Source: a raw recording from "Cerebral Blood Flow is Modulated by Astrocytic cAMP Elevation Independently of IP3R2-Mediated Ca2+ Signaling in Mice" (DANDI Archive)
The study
The authors ask whether a rise in cAMP in mouse cortical astrocytes changes blood vessel diameter, and whether that needs calcium release through the IP3 receptor type 2. The collection includes light-driven cAMP production (bPAC), control and knockout mice, and startle or whisker stimulation as comparisons.

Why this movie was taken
It is one of several startle-session recordings, here from a 20-week-old male C57BL/6j mouse under ketamine-xylazine anaesthesia. Somatosensory cortex is viewed from above with a one-photon macroscope. Astrocytes carry membrane-bound Pink Flamindo, a red sensor that brightens as cAMP rises; vessels are dark and single cells are not resolved. Left: fluorescence, fixed contrast. Right: smoothed change from the first 30 s, black -3% to white +3%, mid-grey none, with each pixel's slow trend removed, so slow real changes may also be reduced. Blood volume, movement and bleaching also alter brightness; motion was not corrected. The whole recording is shown, 0 to 370 s, 10 raw frames (5 per second) averaged per frame, 2 s apart. Startle times and spatial scale are not recorded; the view may be rotated or mirrored. Nobody chose this clip for its content.

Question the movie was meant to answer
Does the astrocyte cAMP signal change during a startle session under anaesthesia, and if so when and where?

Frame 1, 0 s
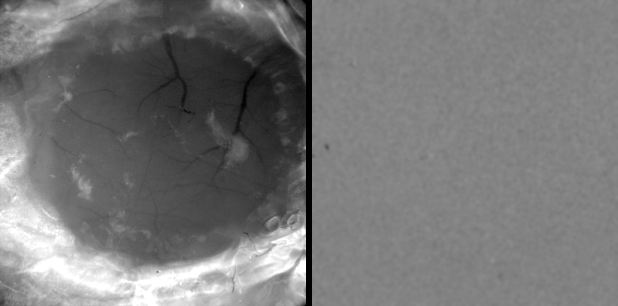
The astrocytes of this mouse's somatosensory cortex carry membrane-bound Pink Flamindo, so their pooled fluorescence reports cAMP across the exposed surface, seen through the window as a dim, fairly even field ringed by much brighter tissue that need not reflect sensor. Branching surface vessels cross it as dark lines because haemoglobin absorbs light; whether each is an artery or vein cannot be told here. The pale patches, including one over a large vessel, are probably tissue or growth at the window rather than cAMP-rich astrocytes.

In other work, startle makes locus coeruleus neurons release noradrenaline; astrocytes answer through alpha-1 receptors, which release calcium via IP3 receptors, and through beta receptors, which drive adenylyl cyclase to make cAMP. The two differ in demand and speed: in awake mice a 10 s air puff raised astrocytic calcium without a detectable cAMP rise, and cAMP needed about 10 s or more of noradrenergic drive and took 30-40 s to peak (PMC6981284). Astrocyte endfeet wrap vessels, so either messenger could influence vessel tone. Ketamine-xylazine should quieten the system further, since alpha-2 agonists suppress locus coeruleus firing. A genuine cAMP response would therefore be a broad swelling over tens of seconds.

For now the astrocytes appear to be at resting cAMP: the change map is nearly uniform mid-grey over cortex and vessels alike. This is expected, as the frame belongs to its own baseline, and it says nothing about absolute cAMP.

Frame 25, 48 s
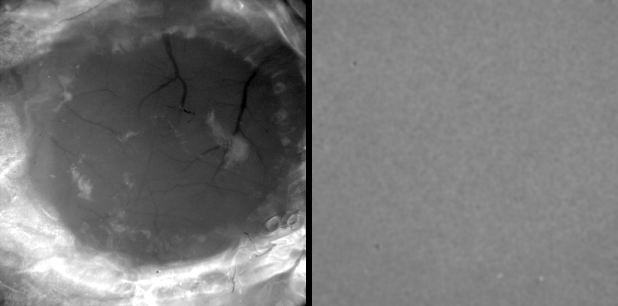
The astrocytes show no resolvable cAMP response over these 48 s, but the cortex and its vessels are not quite still. At 2 s the cortex brightens by about 0.3%, two to three times as much as the tissue at the lower edge, and is back by 4 s. That is too brief for cAMP, which in other work builds over tens of seconds. Afterwards brightness wanders by about 0.2% either way, largely shared by the tissue outside the window, as lamp or camera drift would be.

The surface vessels change together at 38-40 s: the upper vessel, then the large vessel beside it, darkens by about 0.1% relative to its flanks, just as the cortex brightens by about 0.2%, and both recover by 42-44 s. Both vessels darkening without a matching bright edge suggests slightly more absorbing blood rather than a sideways shift. Their calibre does not measurably widen, so the change is small. A spontaneous haemodynamic fluctuation, from breathing, blood pressure or arousal, could cause it; which one is a guess.

The absence of a cAMP rise fits low noradrenergic drive under ketamine-xylazine, but without startle times a mouse not yet startled would look the same.

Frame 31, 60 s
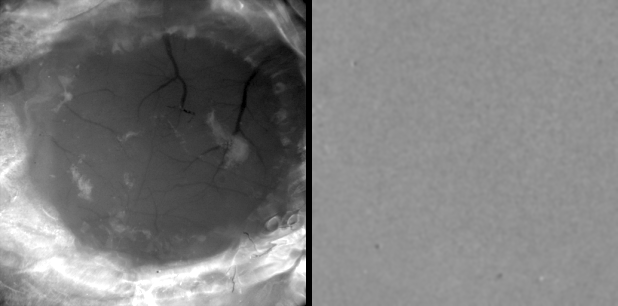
The astrocytes still show no cAMP change that can be told apart from a field-wide drift. The map stays near baseline from 50 to 56 s, then brightens by about 0.4% between 56 and 58 s and holds at 60 s. This step is slightly stronger over the bright tissue ringing the window than over sensor-bearing cortex and has no focus or spreading front. A fluctuation in illumination or detection is therefore the likeliest cause. A small cAMP rise hidden beneath it cannot be excluded.

The step's speed also fits poorly with astrocyte signalling: in mouse cortex, noradrenaline-driven astrocytic cAMP took 30-40 s to peak, although Pink Flamindo itself can follow within about 5 s (PMC6981284). The surface vessels keep their calibre and leave no trace along their walls in the map, so neither dilation nor a local blood-volume change is evident. Without startle times, the step cannot be tied to a stimulus.

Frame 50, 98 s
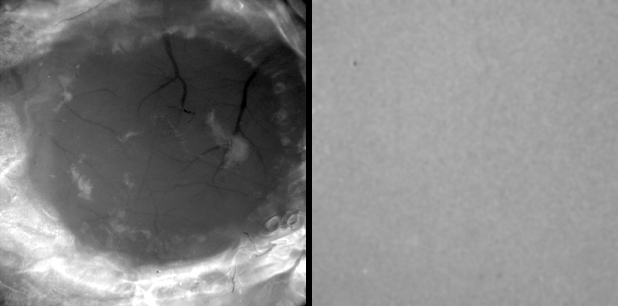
The cortical vessels probably fill slightly during this interval, while the astrocytes give no convincing cAMP rise. Brightness peaks near 0.65% at 72 s over cortex and surroundings alike, then the cortex sinks until it lies 0.1-0.2% below the lower-edge tissue from 76 to 90 s, as a faint dark disc bounded below by the window margin. Both surface vessels darken relative to their flanks from about 90 s, most clearly at 94 s. Extra absorbing blood would dim cortex and vessels together; falling cAMP could dim the cortex but would not darken the vessels against it.

At 98 s the cortex jumps by 0.3-0.4% within 2 s, to almost 1% above baseline, about twice to three times the gain of the lower-edge tissue. A signal centred on cortex is where sensor-bearing astrocytes lie, but this speed is wrong for receptor-driven cAMP, which in other work takes tens of seconds. A brief fall in absorbing blood is one alternative, since even inert GFP in mouse cortex varies with vessel tone (PMC12119086). Only a rise that lasts would favour noradrenergic drive.

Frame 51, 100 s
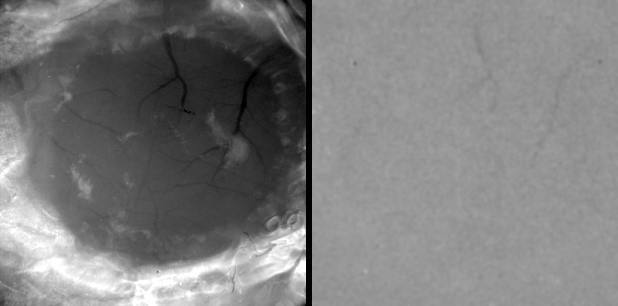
The surface vessels, rather than the astrocytes, show the clearer change. The upper vessel, its fork and the large vessel beside it now stand out together as thin dark traces in the change map, 0.15-0.3% below the surrounding cortex, the strongest vascular signal so far. More absorbing blood, from slight dilation or fuller vessels, would do this, and the shared timing would fit a change in arousal, neural drive or blood pressure. No bright edge pairs with the dark one, which argues against a sideways shift, although a small focus change remains possible. Calibre does not measurably widen, so dilation is still only a guess.

The timing links this to the cortex: the vessels darken most just 2 s after the cortex flashed brighter at 98 s. Brightness meanwhile falls back by 0.3-0.4% in the cortex but only about half as much at the lower edge, so the flash was largely cortical and lasted about 2 s. Phosphodiesterases and sensor unbinding would hardly clear a cAMP rise that fast. A haemodynamic sequence, in which blood briefly leaves and then refills the cortex, is a plausible guess.

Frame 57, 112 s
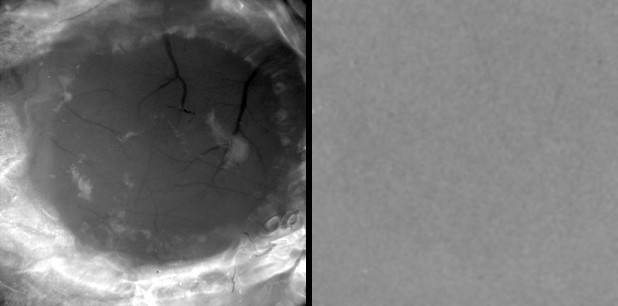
The surface vessels recover quickly from their filling at 100 s. Their dark traces are essentially gone by 102 s, then return more faintly along both vessels at 110-112 s, just under 0.1% below their flanks. A dilation sustained by astrocyte messengers would normally take several seconds or more to relax, so brief changes in blood content, from breathing, blood pressure or spontaneous vasomotion, fit better. Vasomotion, the slow tone changes of arterioles near 0.1 Hz in other work, would suit a return after about 10 s, but two appearances cannot establish a rhythm. The two vessels darken together, which favours a shared drive over local tissue movement.

The astrocytes give no sign of a cAMP rise: Pink Flamindo brightness drifts down by about 0.3% from 102 to 112 s, ending only slightly above baseline. Cortex and the tissue outside the window fall nearly together, so this looks like drift, and no slow growth within the cortex has followed to support noradrenergic drive.

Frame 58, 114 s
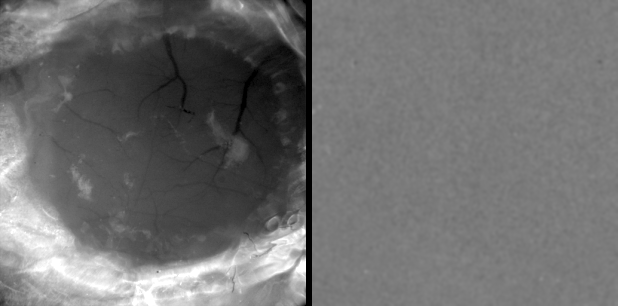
The astrocytes give no evidence of a cAMP change here. Pink Flamindo brightness drops by roughly 0.4% within 2 s, returning to about its baseline level, and the drop is just as large over the tissue ringing the window as over sensor-bearing cortex. Falling cAMP would need phosphodiesterase to break it down and the sensor to release it, which probably takes longer than this and should be confined to the cortex. This step is the counterpart of the abrupt rise at 56-58 s, so the light source or detector probably wanders between levels. The raised brightness in between is therefore poor evidence of noradrenergic drive.

The surface vessels keep their calibre, and the hint of dark traces at 112 s has faded to almost nothing. More blood in the vessels would darken cortex unevenly, most along their course, so a blood-volume increase does not explain this uniform drop either.

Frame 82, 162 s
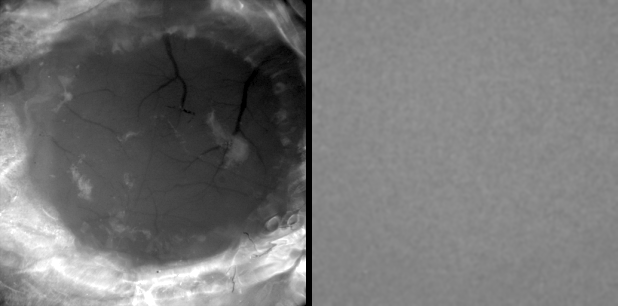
The astrocytes show no sustained cAMP response over these 48 s. Brightness continues down to about -0.3% at 116-118 s, recovers to baseline by 130 s, drops by roughly 0.4% in the cortex within 2 s at 132 s, then climbs unevenly to about 0.25% above baseline at 162 s. Tissue outside the window joins each turn, although the 132 s drop is only about a third as large at the lower edge. Neither the abrupt falls nor the reversals resemble one startle-evoked rise followed by phosphodiesterase-driven decay; unstable illumination and changing blood content are likelier sources.

From 158 s the cortex is slightly brighter than the lower-edge tissue, by about 0.1%. Astrocyte cAMP could add this if it persisted for tens of seconds, but the cortex lagged that tissue by at least as much at 76-90 s, so blood volume or uneven drift could do the same.

The surface vessels briefly darken again at 158-160 s, by less than 0.1% against their flanks, and are pale again after 162 s. Their calibre does not measurably change, so this is at most another small, passing gain in absorbing blood.

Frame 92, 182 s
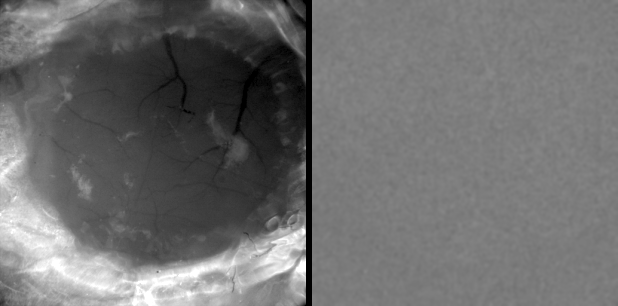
The astrocytes still give no cAMP response that can be separated from other causes. Brightness stays near 0.2% above baseline to 168 s, steps up at 170 s, peaks at about 0.45% by 176 s, then loses 0.3-0.4% within 2 s and is just below baseline at 182 s. The tissue ringing the window takes equal part in the step up and the abrupt fall, so lamp or detector drift explains those best.

A small cortical lead does persist. The cortex stays 0.05-0.2% brighter than the lower-edge tissue throughout, having led it since 158 s. This is long enough for cAMP, but it is tiny beside the 7-15% Pink Flamindo rises that sustained noradrenergic drive produced in single astrocytes in other work (PMC6981284), and tissue above the window shares most of it.

The surface vessels offer a simpler account: from 164 to 182 s they are slightly paler than usual against their flanks. Less absorbing blood would brighten vessels and cortex together, the reverse of the dim cortex and dark vessels near 90 s. Their calibre does not measurably change, so a slow fall in blood volume is probable rather than shown.

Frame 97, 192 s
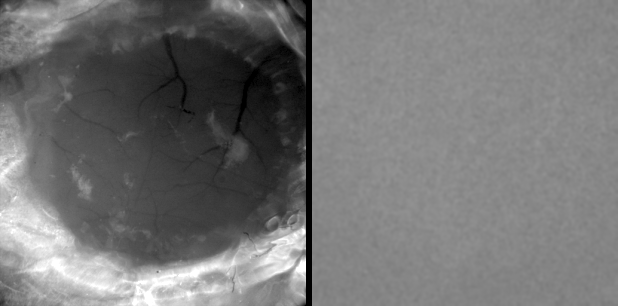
The astrocytes again show no cAMP rise that stands apart from the other fluctuations. Brightness sits about 0.1% below baseline at 184 s, climbs by 188 s, pauses at 190 s and gains about 0.2% at 192 s to reach nearly 0.3%. The first part is shared by cortex and surroundings, as drift would be. The last 2 s are different: the cortex gains three to four times as much as the tissue at the lower edge, much as it did at 98 s.

The small cortical lead over the lower-edge tissue, present since 158 s, has narrowed to about 0.05% before this jump. A slow cAMP rise could have produced and then lost it, but the vessels were pale over the same period, so reduced blood volume accounts for both. A jump completed within 2 s is too quick for receptor-driven cAMP synthesis, which took tens of seconds in other work, and more likely reflects a fast change in absorbing blood.

The surface vessels keep their calibre and leave no dark traces up to 192 s.

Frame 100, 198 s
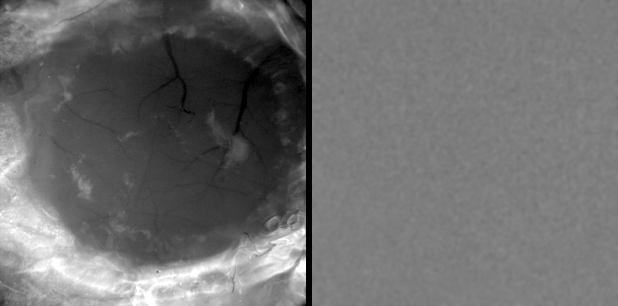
The astrocytes do not sustain the brightening seen at 192 s. The cortex loses roughly 0.3% by 194 s, then stays close to baseline through 198 s. Had noradrenaline driven a cortex-wide cAMP rise, the signal should have outlasted the stimulus by many seconds while phosphodiesterases cleared the cAMP; in other work such rises lasted about two minutes (PMC6981284). Vanishing within one 2 s step rules cAMP out as the main cause.

The lower-edge tissue falls by less than half as much as the cortex, while tissue just above the window falls with it. The brief flash was therefore centred on the cortex rather than spread evenly like a lamp fluctuation, and a passing change in blood absorption fits it better. The fall also ends the cortical lead that had lasted since 158 s.

The upper vessel darkens slightly at 194 s, by less than 0.1% against its flanks, and recovers by 196 s, but the large vessel does not follow. On its own this is too weak to call filling. A smaller astrocyte response could still be hidden.

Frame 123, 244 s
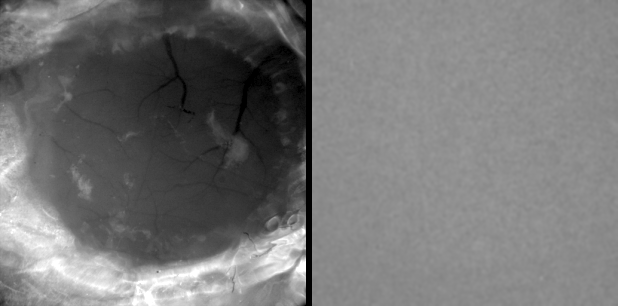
The astrocytes show no slow cAMP build-up here, although the interval ends with a brief cortical brightening. Brightness wavers between baseline and -0.25% from 202 to 228 s, steps up by about 0.2% over 230-232 s across cortex and surroundings alike, and stays near 0.1% until 242 s. The cortex then gains about 0.3% within 2 s to reach 0.4% at 244 s. It is this jump, not a gradual climb, that lifts the signal, so adenylyl cyclase outpacing phosphodiesterase is a poor explanation.

The lower-edge tissue gains less than half as much as the cortex in that jump, as in the flashes at 98 and 192 s. A fast fall in absorbing blood could produce such a flash; an illumination change should have scaled the whole field alike. Only a signal that continues would favour noradrenergic drive.

The surface vessels darken faintly and together at about 214 s and again at 220 s, by less than 0.1% relative to their flanks, and recover within seconds. They keep their apparent calibre, so these are at most small passing gains in blood content.

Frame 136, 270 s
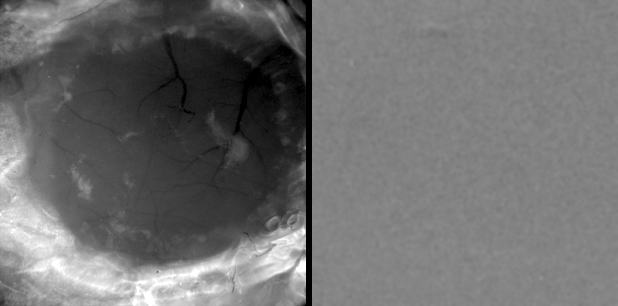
The surface vessels, not the astrocytes, carry on the event of 244 s. At 246 s the upper vessel and the large vessel beside it darken together by about 0.1% against their flanks, 2 s after the cortex flashed brighter, and recover by 248 s. The order matches 98-100 s. A brief loss of absorbing blood followed by refilling could explain it, probably driven by breathing, blood pressure or arousal; the vessels do not measurably widen.

The astrocytes themselves show no lasting change. Brightness falls by roughly 0.3% to near baseline by 248 s, then wavers by about 0.1-0.2% through 270 s with cortex and surrounding tissue moving together, so the cortex neither pulls ahead nor outlasts its surroundings as a cAMP rise should.

One local change does persist. Tissue at the upper window margin, beside where the upper vessel enters, shows a small dark patch from about 258 s that remains at 270 s, with a faint lighter band above it. This light-dark pair lies on pale tissue with a sharp edge, so a slight local shift of that tissue, or of fluid over it, is the likeliest cause. Falling astrocyte cAMP would be unlikely to produce the lighter band.

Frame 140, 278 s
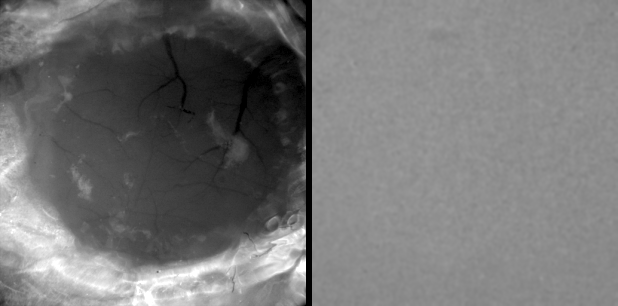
The astrocytes give no cAMP rise that can be assigned to them, though the cortex brightens abruptly again. Pink Flamindo brightness edges up at 272 s, slips to about baseline by 276 s, then gains about 0.4% in the cortex at 278 s. Tissue just above the window gains as much, but the lower-edge tissue less than half. This uneven, cortex-centred jump resembles those at 98, 192 and 244 s rather than a lamp step. Its completion within 2 s is far faster than noradrenaline-driven cAMP build-up in other work, so a fast change in blood absorption is the better guess; only a signal that lasts would favour astrocytes.

The dark patch at the upper window margin persists, although its lighter band is hard to make out by 278 s. A bright speck near the opposite upper side of the window also shows a tiny light-dark pair, clearest at 274 s. Slight tissue movement at sharp edges would explain both better than local astrocyte signalling. The surface vessels keep their apparent calibre and show at most a faint, passing darkening at 272 s.

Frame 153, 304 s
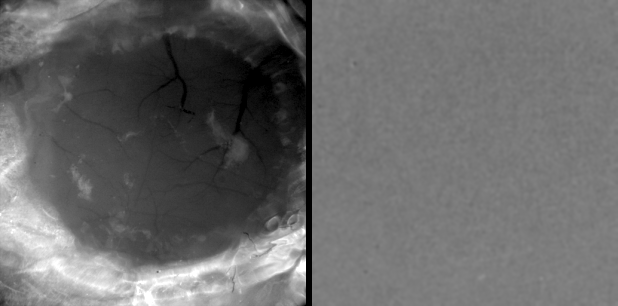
The astrocytes do not sustain the brightening of 278 s, so it gives no support for a startle-evoked cAMP rise. The cortex peaks at about 0.5% at 280 s, halves by 282 s and stays near 0.3% until 292 s together with its surroundings. During 280-282 s both surface vessels darken faintly, by about 0.07% against their flanks, and then recover; this is weaker than the filling after earlier flashes but falls in the same place in the sequence.

A second brightening, at 298 s, is of another kind: cortex and surrounding tissue rise alike by about 0.35% in 2 s and fall alike by 0.3-0.4% between 302 and 304 s. Such an on-off change in equal proportion everywhere is what a lamp or detector would give, not cAMP synthesis and phosphodiesterase-driven decay. The cortex now lies about 0.1% below the lower-edge tissue, within the range blood volume or drift has produced before.

The dark patch at the upper window margin fades from 280 s and is gone by about 286 s, fitting a temporary shift of tissue or fluid. The bright speck's light-dark pair persists, so a tiny displacement probably remains. The vessels do not measurably widen.

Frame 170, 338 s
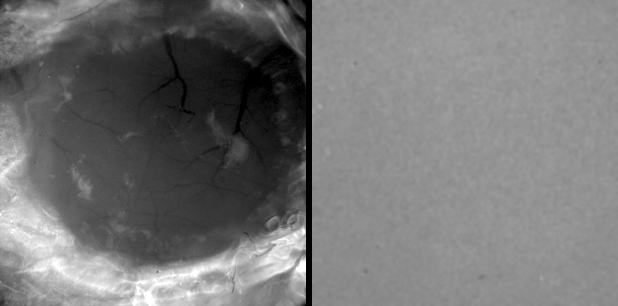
The cortical vessels fill briefly twice, while the astrocytes show no cAMP response. At 308 s the upper vessel darkens by about 0.14% against its flanks and the large vessel more weakly. At 324 s both darken by about 0.1% as the whole cortex dims by 0.35% within 2 s, leaving a dark disc that respects the window margin while the lower-edge tissue falls much less. The 324 s event directly follows a 0.2% cortical flash at 322 s, repeating the bright-then-dark order of 98-100 and 244-246 s. Extra absorbing blood would darken vessels and cortex together like this; cAMP could not fall so fast. Breathing, blood pressure or arousal could be the drive, which is a guess.

Brightness otherwise stays near baseline until 338 s, when the cortex gains over 0.4% within 2 s, against less than 0.3% at the lower edge. The speed again argues against adenylyl cyclase; some of it is shared by the whole field, so the lamp probably contributes.

The vessels keep their apparent calibre. Small dark specks in the lower-edge tissue, one replacing a light spot seen at 304 s, persist from 316 s and are probably displaced tissue or debris.

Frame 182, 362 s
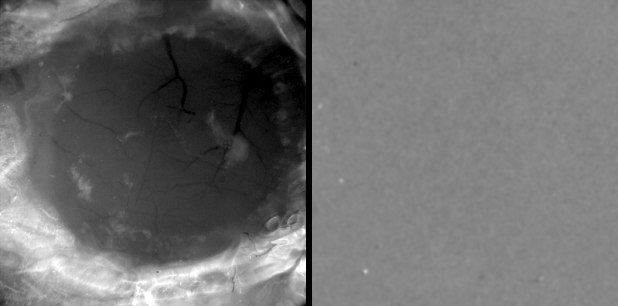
The surface vessels fill briefly just after the 338 s brightening: at 340 s the upper vessel and the large vessel beside it darken together by about 0.13% against their flanks, and both recover by 342 s. This again places vessel darkening 2 s after a cortical flash, so the pair probably forms one haemodynamic event. Neither vessel measurably widens, and another very faint trace along the upper vessel at 358 s is gone by 362 s.

The astrocytes do not turn the brightening into a lasting cAMP rise. Brightness settles near 0.3% by 342 s, the cortex flashes up by about 0.25% at 346 s, over twice the gain of the lower-edge tissue, and loses most of this by 348 s. It stays at 0.3-0.4% to 356 s, then slides to 0.1% at 362 s. The surroundings share the plateau and slide, so drift explains them better than phosphodiesterase-driven decay.

A speck in the lower-edge tissue turns from dark to bright at 340-342 s, and another bright speck near the window margin appears at 352 s; both persist. Such sharp, isolated changes probably reflect displaced tissue or debris rather than local astrocyte signalling.

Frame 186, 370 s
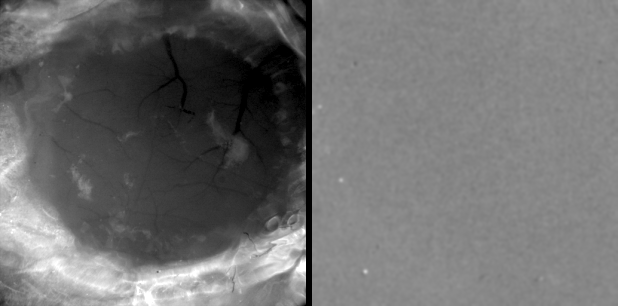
The astrocytes finish the recording without a cAMP rise that stands apart from its surroundings. Brightness gains less than 0.2% at 364 s, slips back by 368 s and ends about 0.15% above baseline, with the cortex about 0.1% below the tissue at the lower edge. The upper surface vessel leaves at most a trace at 366 s, and the vessels keep their apparent calibre. The isolated specks persist, as displaced tissue or debris would.

Across the session, the cortex repeatedly brightened for about 2 s, and its vessels often darkened 2 s later. Its only sustained lead over the lower-edge tissue, about 0.1% from 158 to 192 s, coincided with pale vessels. Changing blood content therefore explains the cortical signals better than cAMP, while equal steps across the field point to the lamp or detector.

Suppressed noradrenaline release under ketamine-xylazine could explain the missing cAMP response, but a brief startle may be too little anyway: even in awake mice a 10 s air puff raised astrocytic calcium without detectable cAMP (PMC6981284). Without startle times, these cannot be separated. cAMP changes of a few tenths of a percent, or slow ones removed with the trend, could still be hidden.

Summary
Noradrenaline released by locus coeruleus neurons can drive astrocytic cAMP synthesis through beta-adrenergic receptors. In mouse cortex this needed about 10 s or more of noradrenergic drive and took 30-40 s to peak (PMC6981284). Astrocyte endfeet wrap vessels, so cAMP could influence vessel tone. Xylazine, an alpha-2 agonist, should quieten the locus coeruleus.

Here the astrocytes showed no separable cAMP response; brightness stayed within about 1% of baseline. Two fast patterns recur. Steps of 0.3-0.4% at 58, 114, 178, 298 and 304 s change cortex and surrounding tissue almost equally, as a lamp or detector would. Brief flashes at 2, 98, 192, 244, 278-280, 322, 338 and 346 s are stronger over the cortex than at the lower edge and mostly fade within a few seconds.

The surface vessels darkened together against their flanks by about 0.1-0.2% at 38-40, 100, 246, 324 and 340 s, often 2 s after a flash, and mainly along the upper vessel at 308 s. At 324 s the whole cortex dimmed with them. The upper vessel's calibre did not measurably change. This points to small, repeated changes in blood content.

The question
The movie answers this only partly. It shows no large, lasting cAMP rise in astrocytes: the flashes at 98, 192 and 244 s are lost within about 2 s, too fast for cAMP. By comparison, a mouse of this collection with light-driven cAMP production kept a cortical rise of about 10% for tens of seconds, roughly twice that of its margins. Here the only sustained cortical lead, about 0.1% from 158 to 192 s, came with pale vessels, so lower blood volume explains it at least as well. The movie cannot say when or where a smaller response occurs, because lamp steps, blood absorption and trend removal could hide one. Nor can it show that anaesthesia blocked the response: startle times are missing, and even in awake mice a 10 s air puff gave no detectable astrocytic cAMP rise (PMC6981284). The vascular events are not evidence of cAMP.

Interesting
1. The cortex flashes brighter and its vessels darken 2 s later, repeatedly and in the recordings of two other anaesthetised mice. Blood may briefly leave and then refill the cortex, perhaps with a deep breath, a pressure change or arousal. The order is well supported, the cause is a guess. Breathing, blood-pressure and stimulus records with reflectance imaging at a haemoglobin-absorbing wavelength would test it.

2. Slow changes in the cortex follow the vessels: it is dim when they are dark (near 90 s) and bright when they are pale (158-192 s). Blood volume could set much of this apparent cAMP signal, as it does for inert GFP in mouse cortex (PMC12119086). A cAMP-insensitive red sensor in astrocytes would test it.

3. The cortex and the tissue around the window lose a similar 7-8% of raw brightness over the session. Bleaching or lamp decline explains a loss so widely shared better than falling cAMP. The large vessel seems to merge with dark tissue by 370 s because that dim region reaches the floor of the display, so it is not evidence of widening. Untrended raw traces and a lamp monitor would separate bleaching from lamp decline.

